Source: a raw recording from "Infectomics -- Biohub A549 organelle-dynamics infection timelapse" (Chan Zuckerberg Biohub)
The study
Live A549 human lung adenocarcinoma cells carrying fluorescent reporters are imaged in 3D over time on Mantis, a combined label-free and light-sheet fluorescence microscope, either uninfected, with dengue virus or with Zika virus (MOI 5 for each virus). With this marker, 81 fields were filmed per condition, one well each; fields of one well can overlap and are not independent replicates.

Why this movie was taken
It is one field of the dengue well in a systematic collection, not chosen for what it shows, and may be uneventful. Left: fluorescence, green = CAAX-mScarlet (plasma membrane), magenta = H2B-IFP (nucleus). Right: label-free phase of the same field, one plane. 0.260 µm per pixel; 11 frames, 120 min apart, about 5 h to 25 h after infection (taking the archive's 'hours post perturbation' as the first frame). Fluorescence is a projection that may miss part of the cells' depth, shown at gamma 0.7 with fixed contrast; the brightest parts can saturate. Bleaching, drift and focus were not corrected. No channel reports which cells are infected.

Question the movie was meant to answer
How do the shape, membrane, nuclei and number of cells in a dengue-exposed culture behave over this period, and does anything differ from uninfected or Zika-exposed wells?

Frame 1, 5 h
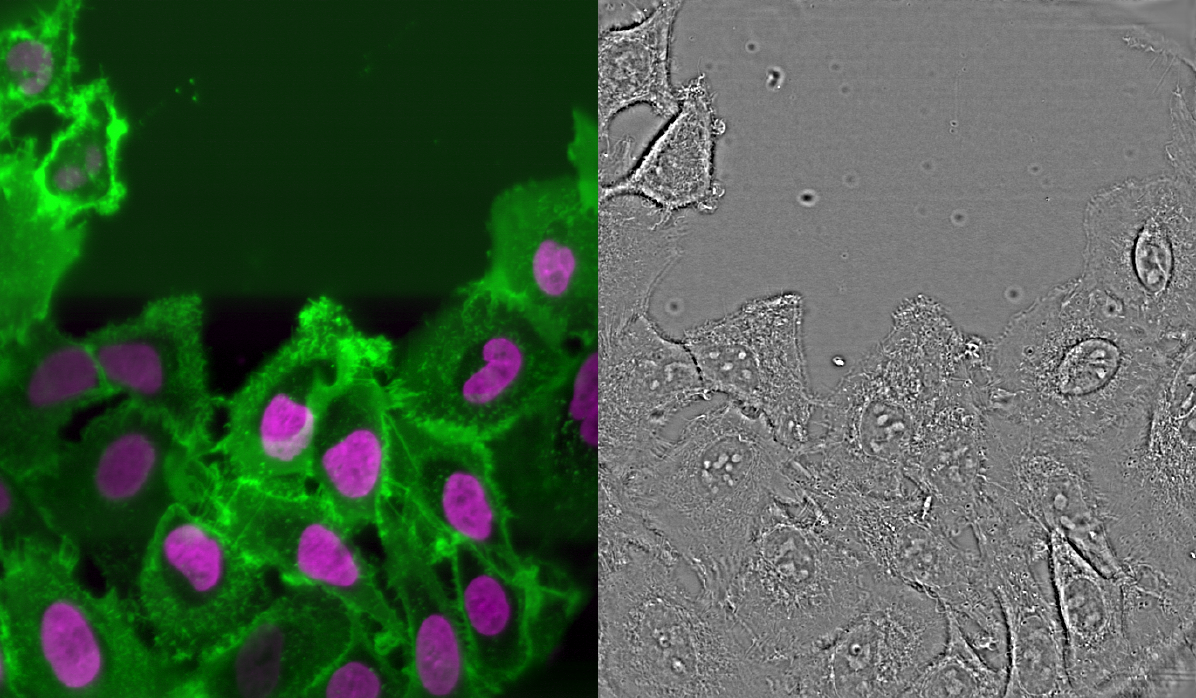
These are A549 cells, an epithelial line from a human lung adenocarcinoma that grows as a flat, adherent, motile and dividing sheet. CAAX-mScarlet is anchored by a lipid tail in the plasma membrane and outlines ruffles, protrusions and contacts. H2B-IFP is built into chromatin and reports nuclear shape and mitosis.

From other work, dengue virus enters by endocytosis, releases its RNA from acidified endosomes, and translates and replicates it on remodelled ER, with new virions typically appearing from about half a day onward. A549 cells can also mount an interferon response. The movie asks whether this cycle alters shape, membrane, nuclei or cell number, though nothing here marks which cells are infected.

At 5 h the culture looks mostly healthy. About twenty cells are spread and in contact, bordering open substrate. Nearly all nuclei are smooth and in interphase with clear nucleoli in phase, and none is fragmented. Cells at the free edge extend ruffled, microvillus-rich margins, probably ready to migrate into the gap. Two cells across the gap differ: they are more contracted, with bright, knobbly membrane and weak H2B signal. One of them holds two small, separate H2B bodies inside a single outline, with no nucleoli evident in phase, so it is probably ending mitosis, though it could be binucleate. Stress or cell-to-cell variation could explain the other, and it is too early to attribute either to dengue. One notched nucleus looks oval in phase, so the projection may be missing part of it.

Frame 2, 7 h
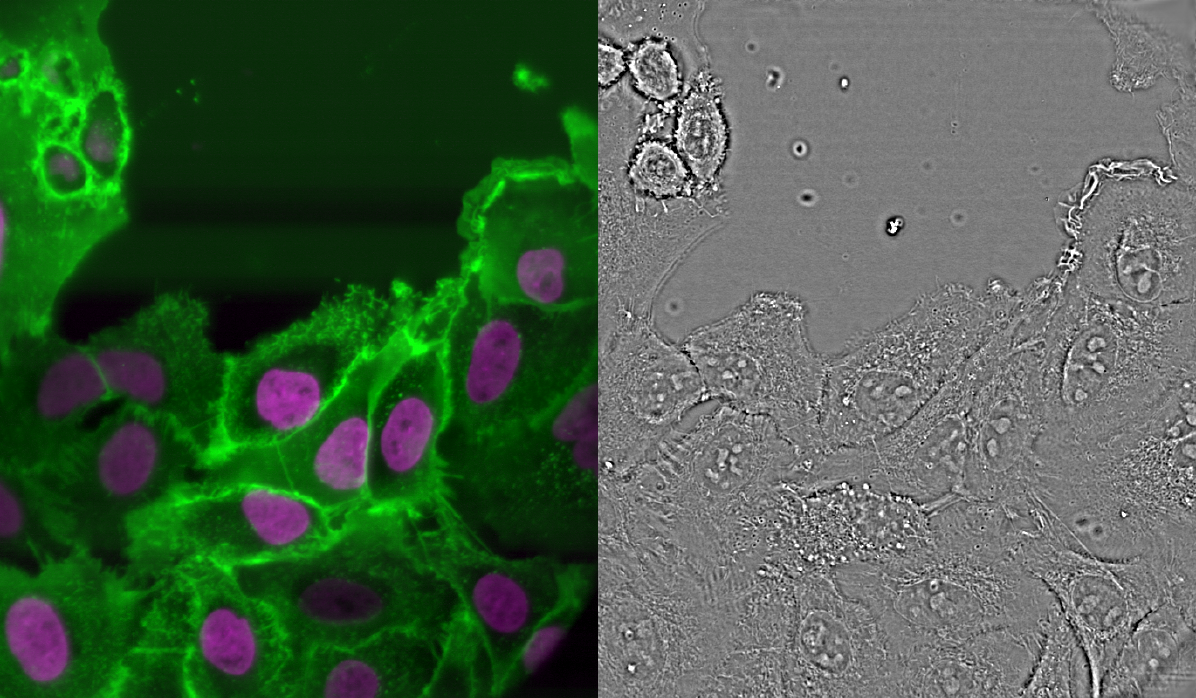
The sheet keeps remodelling and migrating, with no clear sign of virus-induced damage. Along the free edge, one cell has folded its margin into a thick, CAAX-rich ruffle, which typically forms when actin-driven protrusion outpaces adhesion and the membrane folds back. Across the gap, a broad, flat cell has pushed its lamella into open substrate. Inside the sheet, cells have changed neighbours and packed tightly, and one nucleus now lies flattened against a straight contact.

Where two contracted cells with weak H2B stood, there are now about four smaller, rounder ones, also with weak H2B. The cell that held two H2B bodies at 5 h has become two cells, each with a single indented nucleus close to where a body lay, so it has probably completed cytokinesis and its daughters have not yet respread. The other two may also be daughters, though cells could have moved in. This makes stress a less compelling reading of the earlier contraction.

The notched nucleus now appears as a smooth oval, supporting incomplete projection. One granular cell may hold vesicles or surface folds, but its chromatin looks intact. At 7 h, none of this can be assigned to dengue.

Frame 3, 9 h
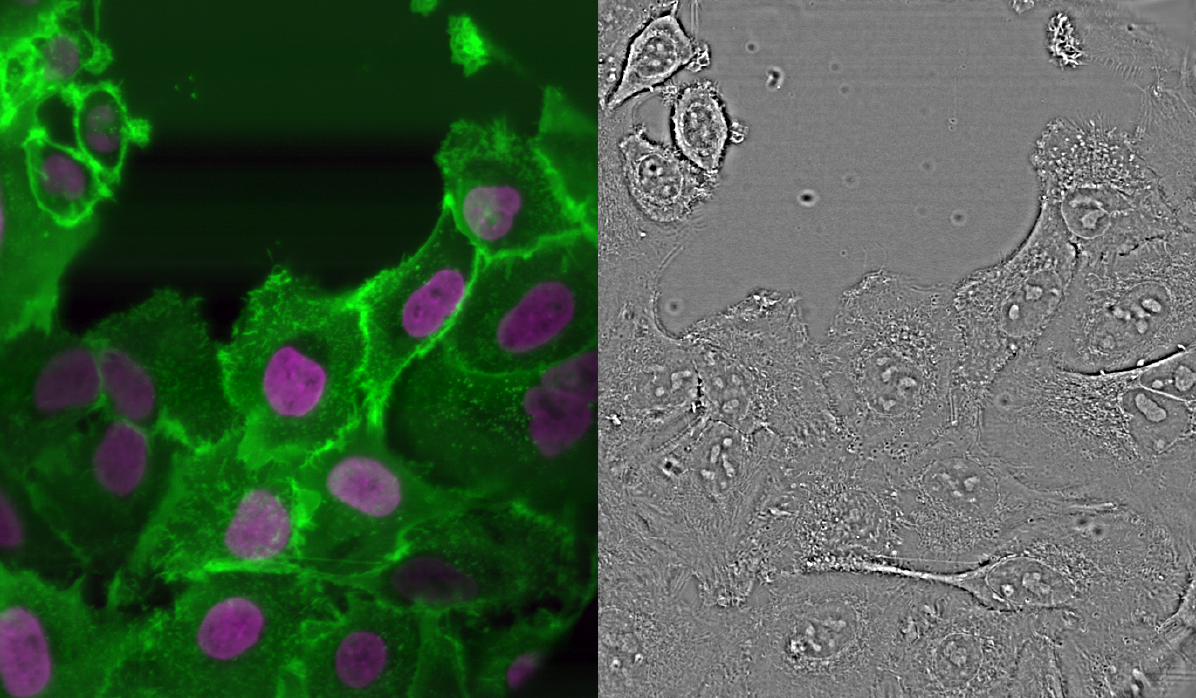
The sheet is reorganising by active crawling, and the thick marginal ruffle proved temporary. The edge cell that carried it has moved into the gap and now presents a flatter, finely textured lamella, so the membrane reserve in the fold was probably taken up by spreading or recycled. Its nucleus is indented, but the chromatin is not fragmented. Behind it, a cell packed inside the sheet at 7 h has probably slipped forward to the free edge, and the neighbouring nucleus that was flattened against it looks oval again. Deeper in, a cell with weak H2B has narrowed and trails a long, CAAX-rich tail, suggesting that its rear adhesions are releasing slowly.

The granular cell has spread and looks smoother, favouring a reversible surface or shape change over damage. Across the gap, the small cells have interphase nuclei with nucleoli, as expected once daughters enter G1; one has become angular, while the others stay compact with knobbly margins, so respreading is slow or some stress persists. The migration seen here needs no viral cause.

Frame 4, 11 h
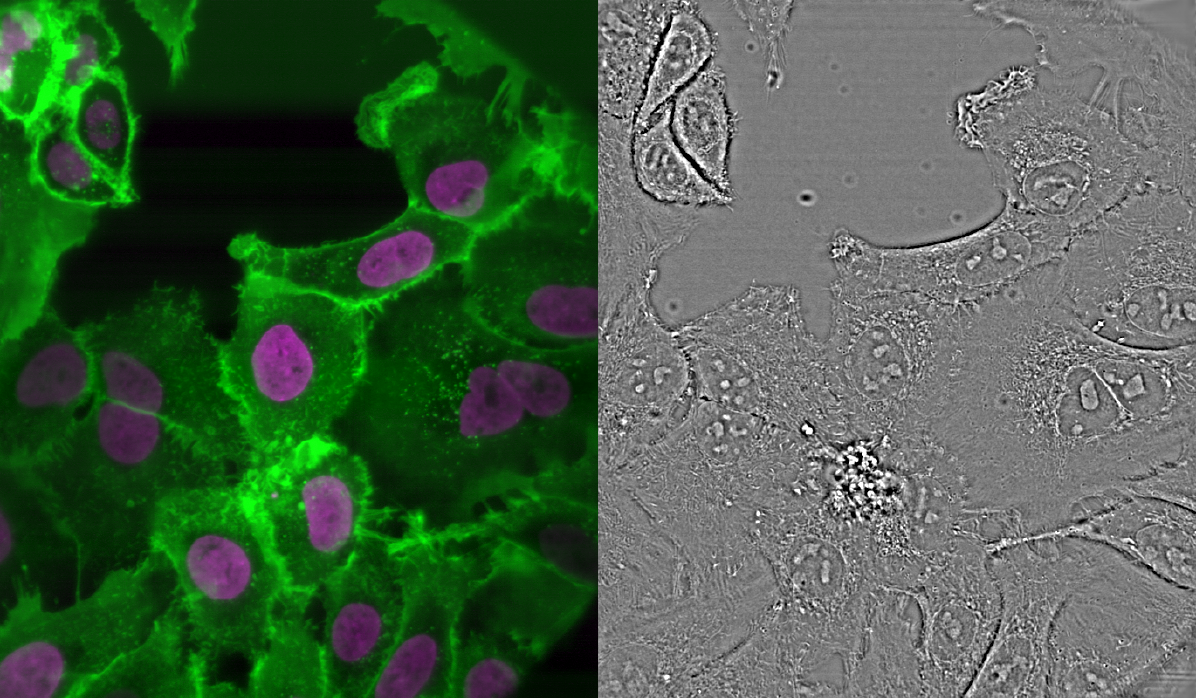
The sheet keeps migrating, and several shapes noted earlier are proving reversible. The narrow edge cell has swung along the gap and pushed a ruffled tip past its neighbour. Its free margin is now a smooth concave arc, the shape expected of a contractile actin cable held between adhesions, though actin is not labelled. The cell next to the arm of the sheet has rebuilt a thick CAAX-rich ruffle at its leading edge. The tailed cell's nucleus has travelled nearly 40 µm, and its tail has shortened behind it, supporting slow release of rear adhesions.

Across the gap, the compact cells have lost most of their knobs and fit together along smoother contacts, which argues against progressive damage.

Deeper in, a phase-dense, CAAX-rich cluster has appeared beside an intact nucleus. Three cells with strong H2B lay in this area at 9 h and two remain, so the cluster could be the remains of the third, although that cell may instead have crossed the nearby field edge; surface blebs or folded membrane are also possible. A broad cell appears to hold two abutting nuclei beside CAAX puncta, probably endosomes; earlier failed cytokinesis could explain it, and dengue need not.

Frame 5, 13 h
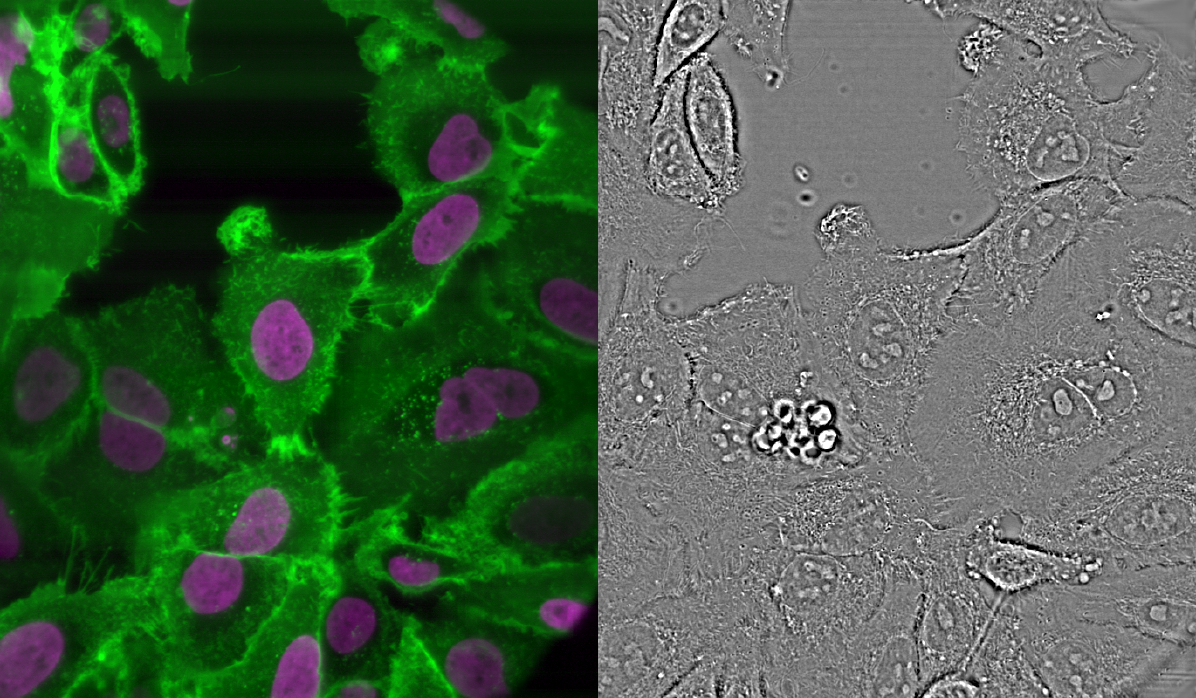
The cluster noted at 11 h now looks like the remnant of a dead cell that a neighbour is handling. It has lost its CAAX-rich tangle, shifted nearly 20 µm, and resolved into rounded, refractile bodies in phase, a few carrying H2B, which fits apoptotic fragments. The cell it lay beside keeps an intact nucleus and has spread smoothly, so blebbing of that cell no longer fits. The bodies lie over the neighbouring cell and may be engulfed there, but a projection and one phase plane cannot prove uptake. The death itself was not seen and cannot be assigned to dengue.

The narrow edge cell has pulled back its tip, leaving thin CAAX-positive strands, probably retraction fibres. The cell behind it now faces the gap, with a ruffle at its front and a tapered rear.

Deeper in, a compact cell with a small interphase nucleus is joined by a thin process to a rounded cell. This could be a recent division or a slow-releasing tail.

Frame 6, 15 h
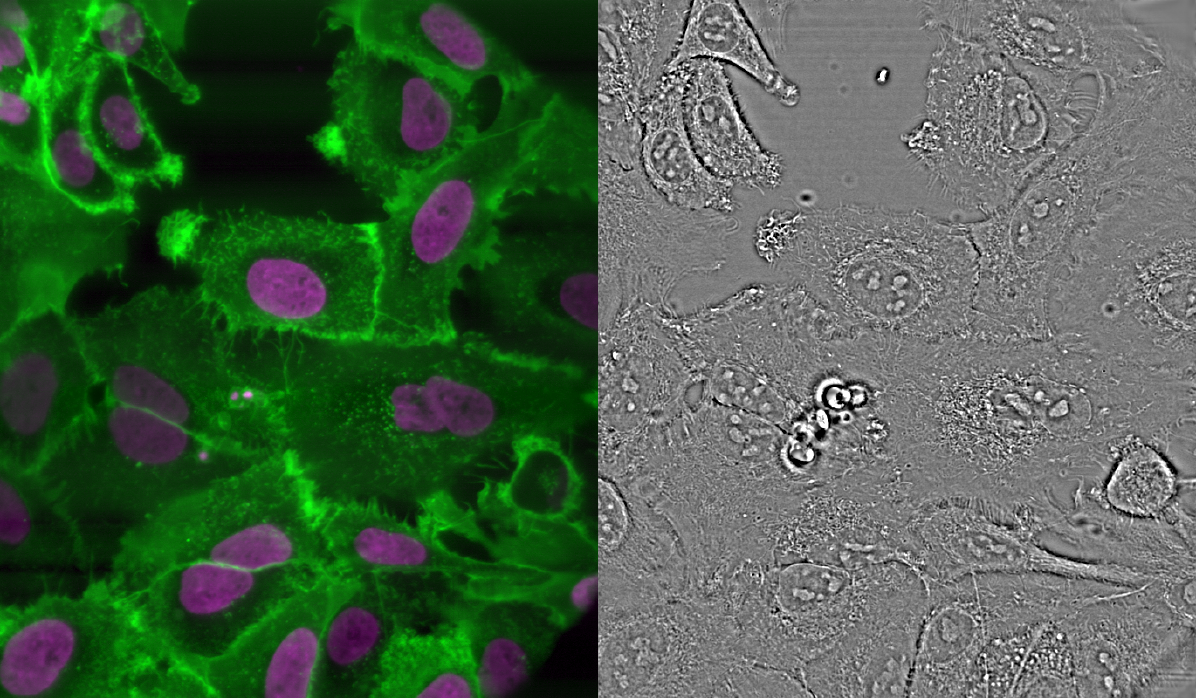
The edge cells are repolarising into the gap and settling into a more continuous sheet. The central edge cell has released its rear anchor deeper in the sheet, leaving thin CAAX-positive strands that are probably retraction fibres. It now lies along the gap, its nucleus turned with the body and its ruffled cap carried forward by about 16 µm. The narrow edge cell has broadened, and the two share a straight, CAAX-rich contact where the concave free arc was. Across the gap, formerly compact cells now send knobbly tips into open substrate, so they remain able to migrate.

The dead-cell bodies have rearranged from a cluster into a chain, with three compact H2B spots, but uptake is still unproven. The compact cell deeper in has spread with a tapered tail.

Near it, a rounded, granular cell with almost no H2B signal stands where a broad, weak-H2B cell lay. This could be mitotic rounding, detachment or early death; its chromatin is too faint to tell, and dengue cannot be assigned.

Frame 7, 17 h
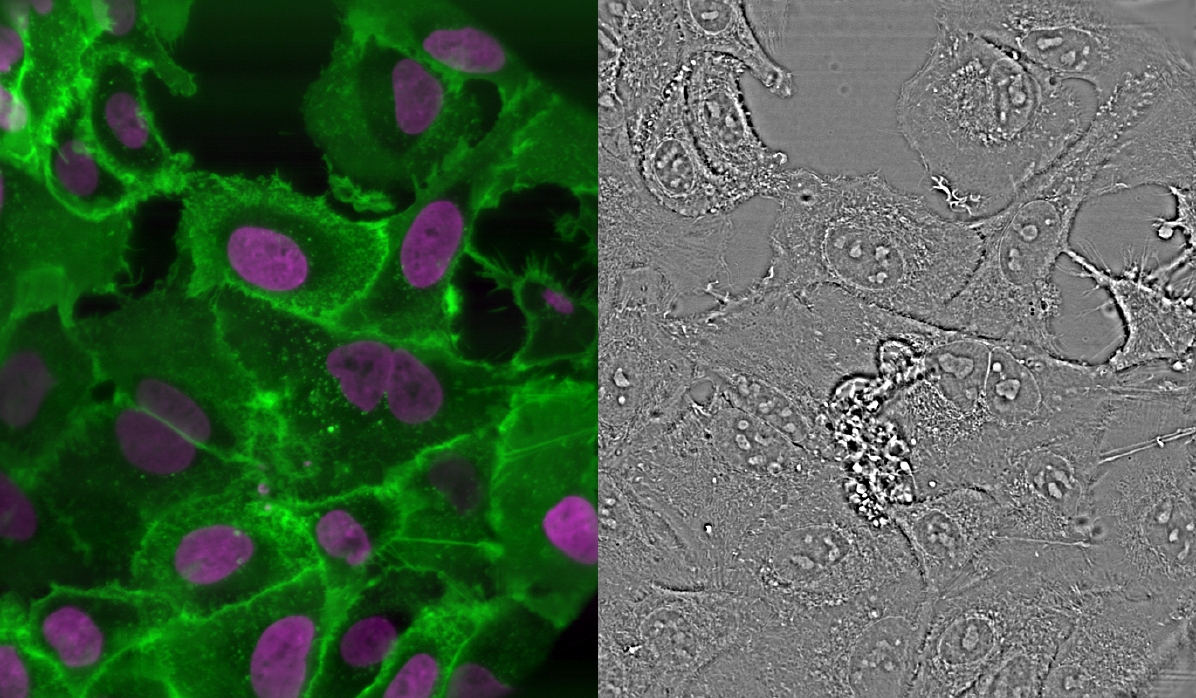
The sheet has probably gained a division and perhaps lost a cell. Near the field edge deep in the sheet, one large nucleus has been replaced by two in neighbouring cells. The one fully in view is notched and about two-thirds the mother's area, and a CAAX-rich contact runs between them, which fits daughters early in G1, although the mitosis itself was missed. The dead-cell material has meanwhile become a larger, more granular cluster. Of two neighbours that shared a long contact beside it at 15 h, only one remains evident, so a second death may have added debris, though an unseen move cannot be excluded.

The rounded cell of 15 h has probably respread as a flattened cell with nucleoli and equally faint H2B, which weakens the early-death reading.

At the gap, the central edge cell has replaced its ruffled cap with a broad lamella that meets or nearly meets the compact cells. Beyond the narrow edge cell, bare substrate now separates the sheet from a spiky, contracted cell with a small nucleus where a broad flat cell lay, suggesting retraction. The two abutting nuclei have shifted together with no CAAX boundary evident between them, supporting one binucleate cell. Dengue still cannot be assigned.

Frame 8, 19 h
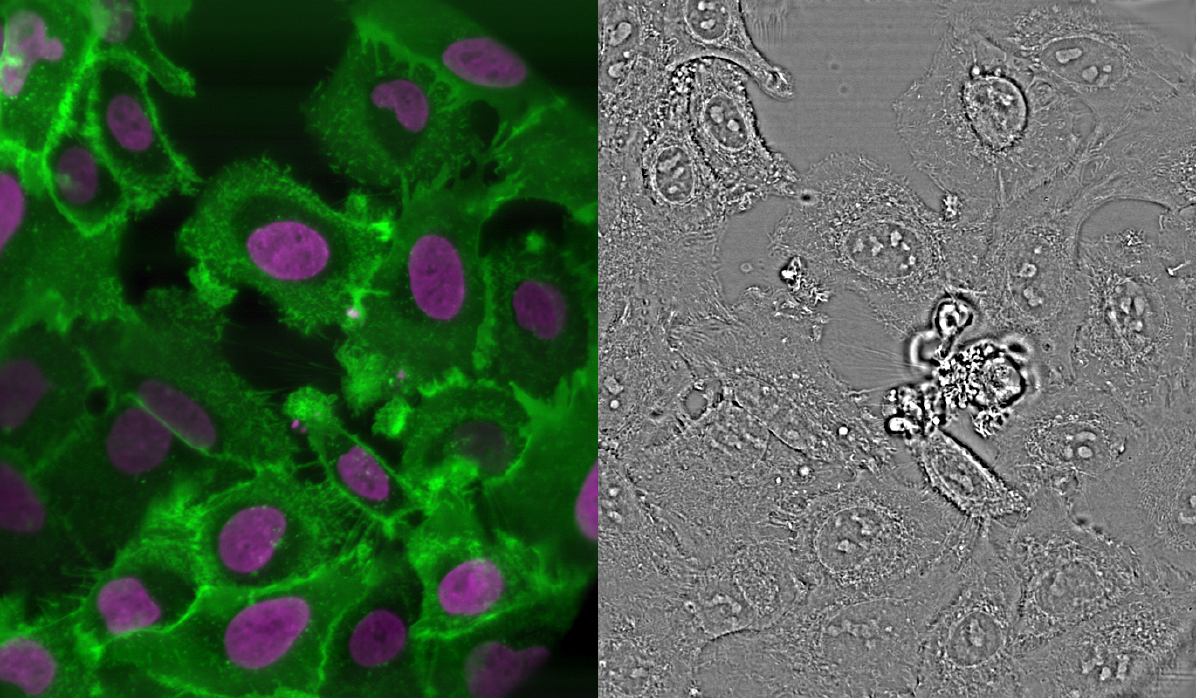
The sheet has probably lost its binucleate cell. Both nuclei have disappeared from view, and bare substrate crossed by thin CAAX-positive strands, probably retraction fibres, has opened across much of the area it covered. In phase, a rounded, refractile mass with bubble-like bodies now lies beside that gap, mixed with the older debris. This fits contraction and detachment during death, but only small H2B spots lie nearby, and a rounded cell could sit above the projected depth, so mitotic rounding or simple detachment remains possible. Viral damage is plausible at this time, but one cell cannot establish it.

Neighbours are responding to the space: a small cell inside the sheet has moved about 16 µm toward it as a narrow, thick spindle, and the faint-H2B cell has spread behind a ruffled front. The spiky, contracted cell has apparently respread with a larger, intact nucleus, so its contraction at 17 h was probably reversible.

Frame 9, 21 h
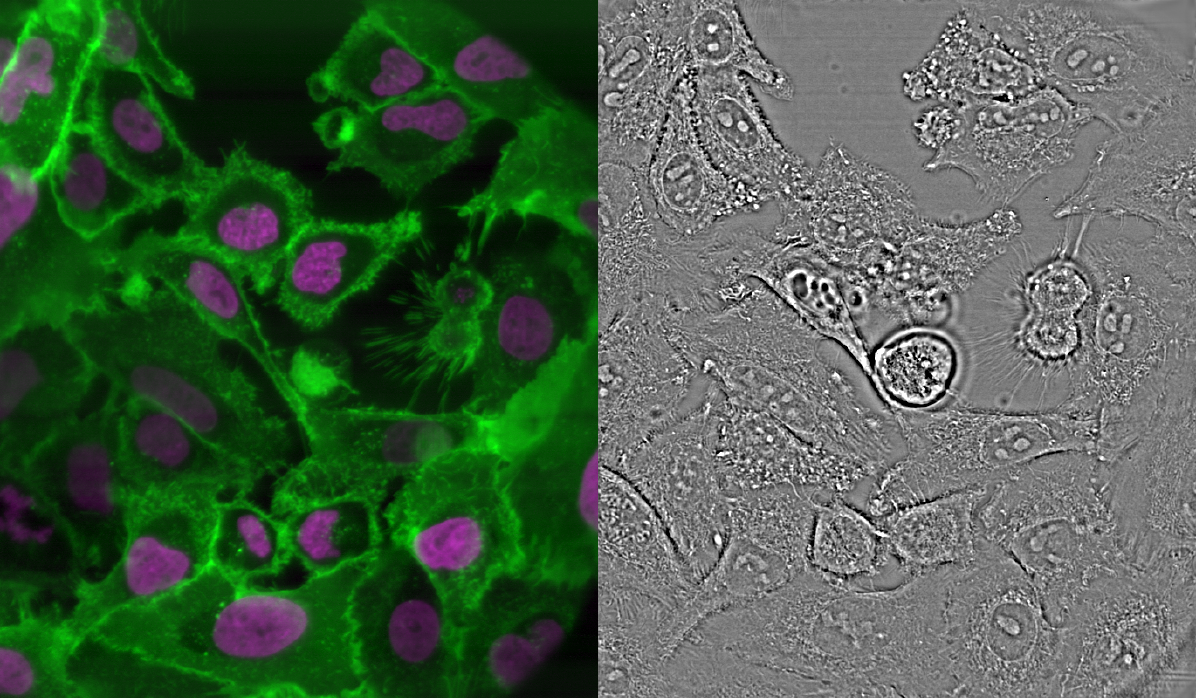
Cell division now dominates: at least three interphase cells of 19 h have probably each become a pair. The central edge cell, a broad cell inside the sheet and the ruffled edge cell at the arm of the sheet are each replaced by two smaller neighbours, with notched or crescent-shaped nuclei among them, typical of early G1 reformation.

Beside the gap, the narrow edge cell is probably in cytokinesis. It has pinched into two lobes in phase, and CAAX-positive retraction fibres radiate from it to its former footprint; in other cells, such fibres hold mitotic cells in place and guide respreading [PMC7614879]. At the field edge, one nucleus has become clumped chromatin, perhaps prometaphase.

The pinched cell shows little H2B, probably because rounded cells rise beyond the projected depth. The smooth sphere now near the binucleate cell's former place could therefore be that cell in prolonged mitosis, or a dying one. The small spindle-shaped cell has meanwhile probably crossed the opening: a nucleus of matching size and H2B now lies about 60 µm away, with a thin process trailing back.

Some cells in this dengue-exposed well clearly still cycle, whether infected or not.

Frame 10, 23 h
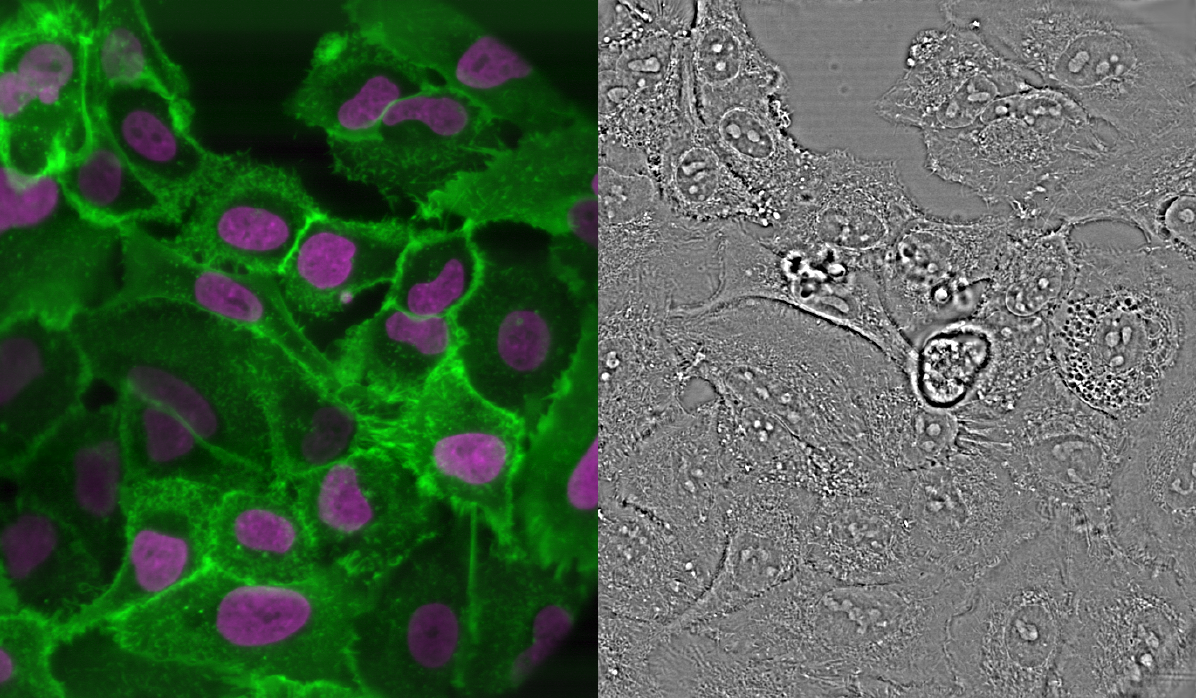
The cell pinched at 21 h has completed division. Two daughters now meet along a CAAX-rich contact, their bent nuclei close against it, and they have respread over much of the footprint marked by the retraction fibres, nearly closing that gap. The earlier daughter pairs are larger, and most of their nuclei are smoother, fitting progress through G1. The clumped chromatin at the field edge has given way to a smooth nucleus, so that cell probably exited mitosis with its sister out of view.

The refractile sphere, in contrast, has shrunk and become irregular without visible H2B. After about four hours rounded, death now seems likelier than prolonged mitosis, although its identity remains uncertain.

Beside the new daughters, a spread cell has filled with phase-dark, probably fluid-filled vacuoles around an intact nucleus. Without clear CAAX rims, swollen endolysosomes or dilated ER are both possible. Flaviviruses can induce vacuolation, but so can other stress; one cell cannot implicate dengue.

